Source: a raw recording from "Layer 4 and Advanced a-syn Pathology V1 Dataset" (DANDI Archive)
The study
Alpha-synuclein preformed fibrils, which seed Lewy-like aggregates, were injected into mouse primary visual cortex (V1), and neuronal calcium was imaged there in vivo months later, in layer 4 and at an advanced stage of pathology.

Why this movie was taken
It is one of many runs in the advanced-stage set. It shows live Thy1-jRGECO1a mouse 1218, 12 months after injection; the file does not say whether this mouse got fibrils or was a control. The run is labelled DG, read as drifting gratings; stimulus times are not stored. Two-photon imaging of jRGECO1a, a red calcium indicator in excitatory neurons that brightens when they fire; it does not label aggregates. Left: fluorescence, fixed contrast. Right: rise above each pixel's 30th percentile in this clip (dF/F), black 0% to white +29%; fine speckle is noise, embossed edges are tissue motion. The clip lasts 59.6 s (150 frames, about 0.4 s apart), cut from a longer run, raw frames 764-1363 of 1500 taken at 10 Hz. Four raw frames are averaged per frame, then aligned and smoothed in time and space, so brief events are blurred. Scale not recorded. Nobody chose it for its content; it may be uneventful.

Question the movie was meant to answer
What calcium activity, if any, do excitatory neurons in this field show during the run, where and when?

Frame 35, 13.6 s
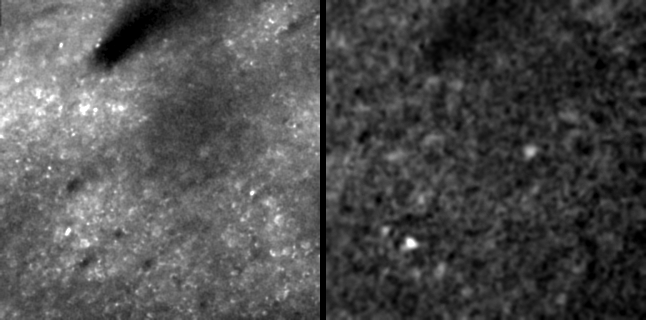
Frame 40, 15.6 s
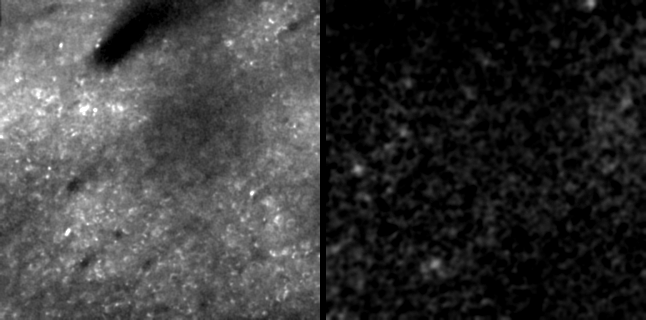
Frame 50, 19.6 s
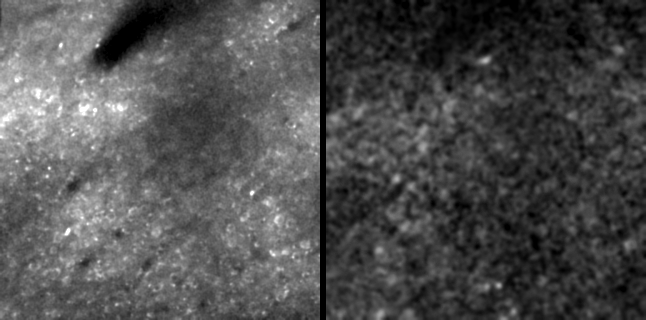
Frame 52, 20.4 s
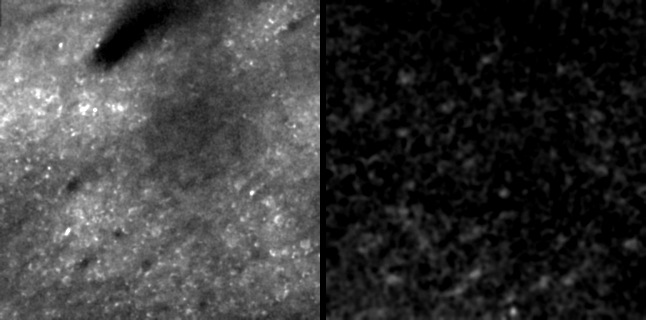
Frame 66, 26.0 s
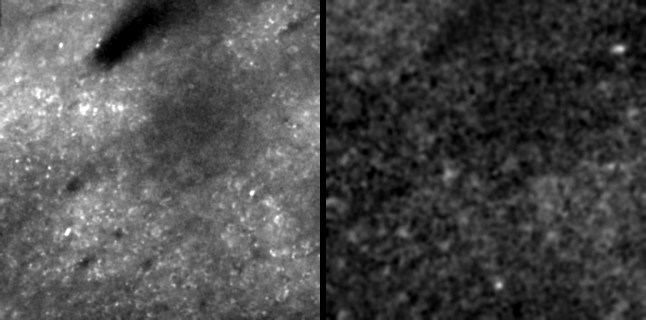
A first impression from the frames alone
Field-wide calcium may repeat a sequence: deep trough, lower-field rise, then top-field rise. Deep troughs occur near 9.6, 25.2, 41.2 and 57.6 s, about 16 s apart. Each is followed within about 1-2 s by neuropil signal that is strong in the middle and lower field and weak at the top (11.2, 27.2, 42.8, 58.8 s). A second pattern also seems to recur: middle or lower signal near 21.6, 37.2 and 53.2 s, then weighting toward the top near 23.6, 38.8 and 54.4-55.6 s. The summary calls trough timing irregular, but that pooled all troughs; these subsets are regular. Those at 18.4, 35.2, 46.0 and 49.6 s fit 16 s less well, and an 8-s period is also possible. Inference: different stimuli could drive retinotopically different inputs in order. Periodic tilt or brain motion and slow cortical-state cycles are alternatives.

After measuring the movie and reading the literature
A possible 16-second brain rhythm, not repeated elsewhere
In one minute of imaging of one mouse's visual cortex, four dimmings about 16 seconds apart were each followed by weaker signal at the top than lower down, but this did not recur in five other movies and nothing ties it to what the mouse was shown.

The tests that would settle this cannot be run: stimulus times are not stored, there is no z-stack, and only 59.6 s of the run is available, under four cycles of the proposed rhythm.

The claim was that neuropil repeats a 16-second sequence: dimming, a rise in the lower field, then one at the top. What is seen is narrower. In 4 of 4 named dimmings the top of the field is relatively weak 1.2-2 s later, and at 3 of 3 named later times it is relatively strong. 'Lower' weighting is clear at only 1 of 3 intermediate times. Bright puncta join the 27.2 s event, so this is not purely neuropil.

Is it more than chance? The evidence conflicts. Testing the reader's own sequence, it exceeds surrogates that keep each signal's spectrum, even when any period from 10 to 20 s is allowed (p<0.01). But the sequence was read off this clip, so that is not independent. Most template-free tests are weaker: no 16-s spectral peak, equal self-similarity at 26 s with a corrected p of 0.12, and 1 of 3 pairs of cycles alike. Lower-then-top is not the general order: the bands mostly move together and the top slightly leads. The named dimmings are not the deepest.

It recurs in 0 of 5 other movies, including 0 of 4 grating runs. Injected sequences of 2 SD would have been found in both other movies of this mouse, weaker ones often missed.

A different rhythm is plain elsewhere: in 3 of 3 grating runs from other mice a 4-second cycle explains 29-42% of field-wide signal, against 2% in the spontaneous run and 8-10% in this mouse's grating runs. I infer it is the trial cycle. Sixteen seconds would be four trials, which leaves a repeating block of gratings possible, but nothing here shows it.

Cause is untested. Motion and contrast proxies account for 61% of the band difference but also respond to diffuse activity. Averaging and smoothing could not create a 16-s rhythm; the short excerpt can make irregular events look regular.

The nearest paper opened, PMC5519560, already describes widely shared, grating-responsive neuropil fluctuations in mouse V1. All that is left as new is a possible 16-s recurrence in 1 of 6 movies, from one mouse whose injection is unknown. I judge irregular field-wide fluctuation with a selected subset most likely (about 60%), and the retinotopic reading unsupported.

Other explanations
1. Stimulus-ordered input every 16 s, for example four 4-s gratings (about 12%). For: surrogate tests in this clip; 16 s is four presumed trials. Against: 0 of 4 other grating runs, including the same mouse; weak 4-s response here; 1 of 3 cycle pairs. Retinotopy itself is untested.
2. Axial or tilting motion (about 15%). For: motion and contrast proxies explain 61% of D against a 29% null level, and removing them lowers 16-s autocorrelation from 0.40 to 0.18. Against: the contrast proxies also fall when diffuse activity rises; lateral residual SD only 0.10-0.16 px; image similarity correlates 0.03-0.26 with D.
3. Slow stimulus-independent alternation near 8 s from cortical state, vasomotion or motion (about 10%). For: 8-s component of D in 3 of 3 movies of mouse 1218 (p 0.06-0.07 here, 0.01-0.02, 0.005-0.008), strongest without stimulation. Against: not significant in this movie in a check, and 0 of 3 other mice reach p<0.05 at 8 s.
4. Raster timing or instrument gain alone (about 3%). Row lag spans of 228, -90 and 157 ms in three 1218 movies differ in sign and two exceed one raw frame; global signal plus its derivative explain 12% of D.

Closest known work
Nearest: PMC5519560 (opened in passages): neuropil in mouse V1 layer 2/3 responds strongly to moving gratings and shares stimulus-independent fluctuations across at least 200 um (noise correlation about 0.82 lightly anaesthetised, 0.67 awake). Same: field-wide coherent, grating-responsive neuropil. Differs: OGB/GCaMP6s, known stimulus times, no fibril model. Left as new: only an unreplicated 16-s band sequence in one clip, not described in the passages read.
PMC7318612 (opened in passages): axial motion mimics activity in mouse V1 imaging; same unresolved rival, but synaptic reporter and locomotion recorded.
PMC6181368 (opened in passages): Thy1-jRGECO1a mice, V1, drifting gratings in eight directions; same indicator, analyses cells.
PMC8643497 (opened in passages): cortical hyperactivity after striatal fibrils; S1, GCaMP6s.
PMC3733618 (abstract only): state-dependent propagating waves in rat visual cortex.
PMC11785254 (abstract only): cortical circuit dysfunction after fibrils.

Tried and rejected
My first draft called the sequence not real; the surrogate tests of checks came out against that and the claim was narrowed. A check's 10-20 s search (p=0.56 and 0.14 here) left out 16.0 s from its grid and is replaced by a check. Raster-scan explanation from a check dropped after a validated estimator. A check's intensity-slope table had an uncentred regressor; corrected in a check. Apparent 8-, 12- and 16-s periods in other mice share a 4-s fundamental. Run-time phases did not align across mice.
Other results against or inconsistent: the spontaneous run's global signal has a weak 16-s component (p 0.018, 0.028, 0.065), so slow power near 16 s does not need stimulation; the 8-s global component here was p=0.000 in a check but 0.07-0.10 with a stricter null; contrast spectra of three other movies had unrelated whitened peaks at 2.5, 2.65 and 9.5 s (family-wise p 0.01-0.02).
Processing: single plane, no projection. Four-frame averaging plus 1-2-1 smoothing passes 16 s with gain 0.99 and 4 s with 0.89; rhythms near 2.44 and 2.25 Hz would alias to them at only 0.03 and 0.11. Aliasing already in the raw 10 Hz frames cannot be tested. Bands were measured from the fluorescence panel with the display curve inverted, so the dF/F baseline cannot create the timing. The excerpt can: under four cycles makes chance regularity easy.

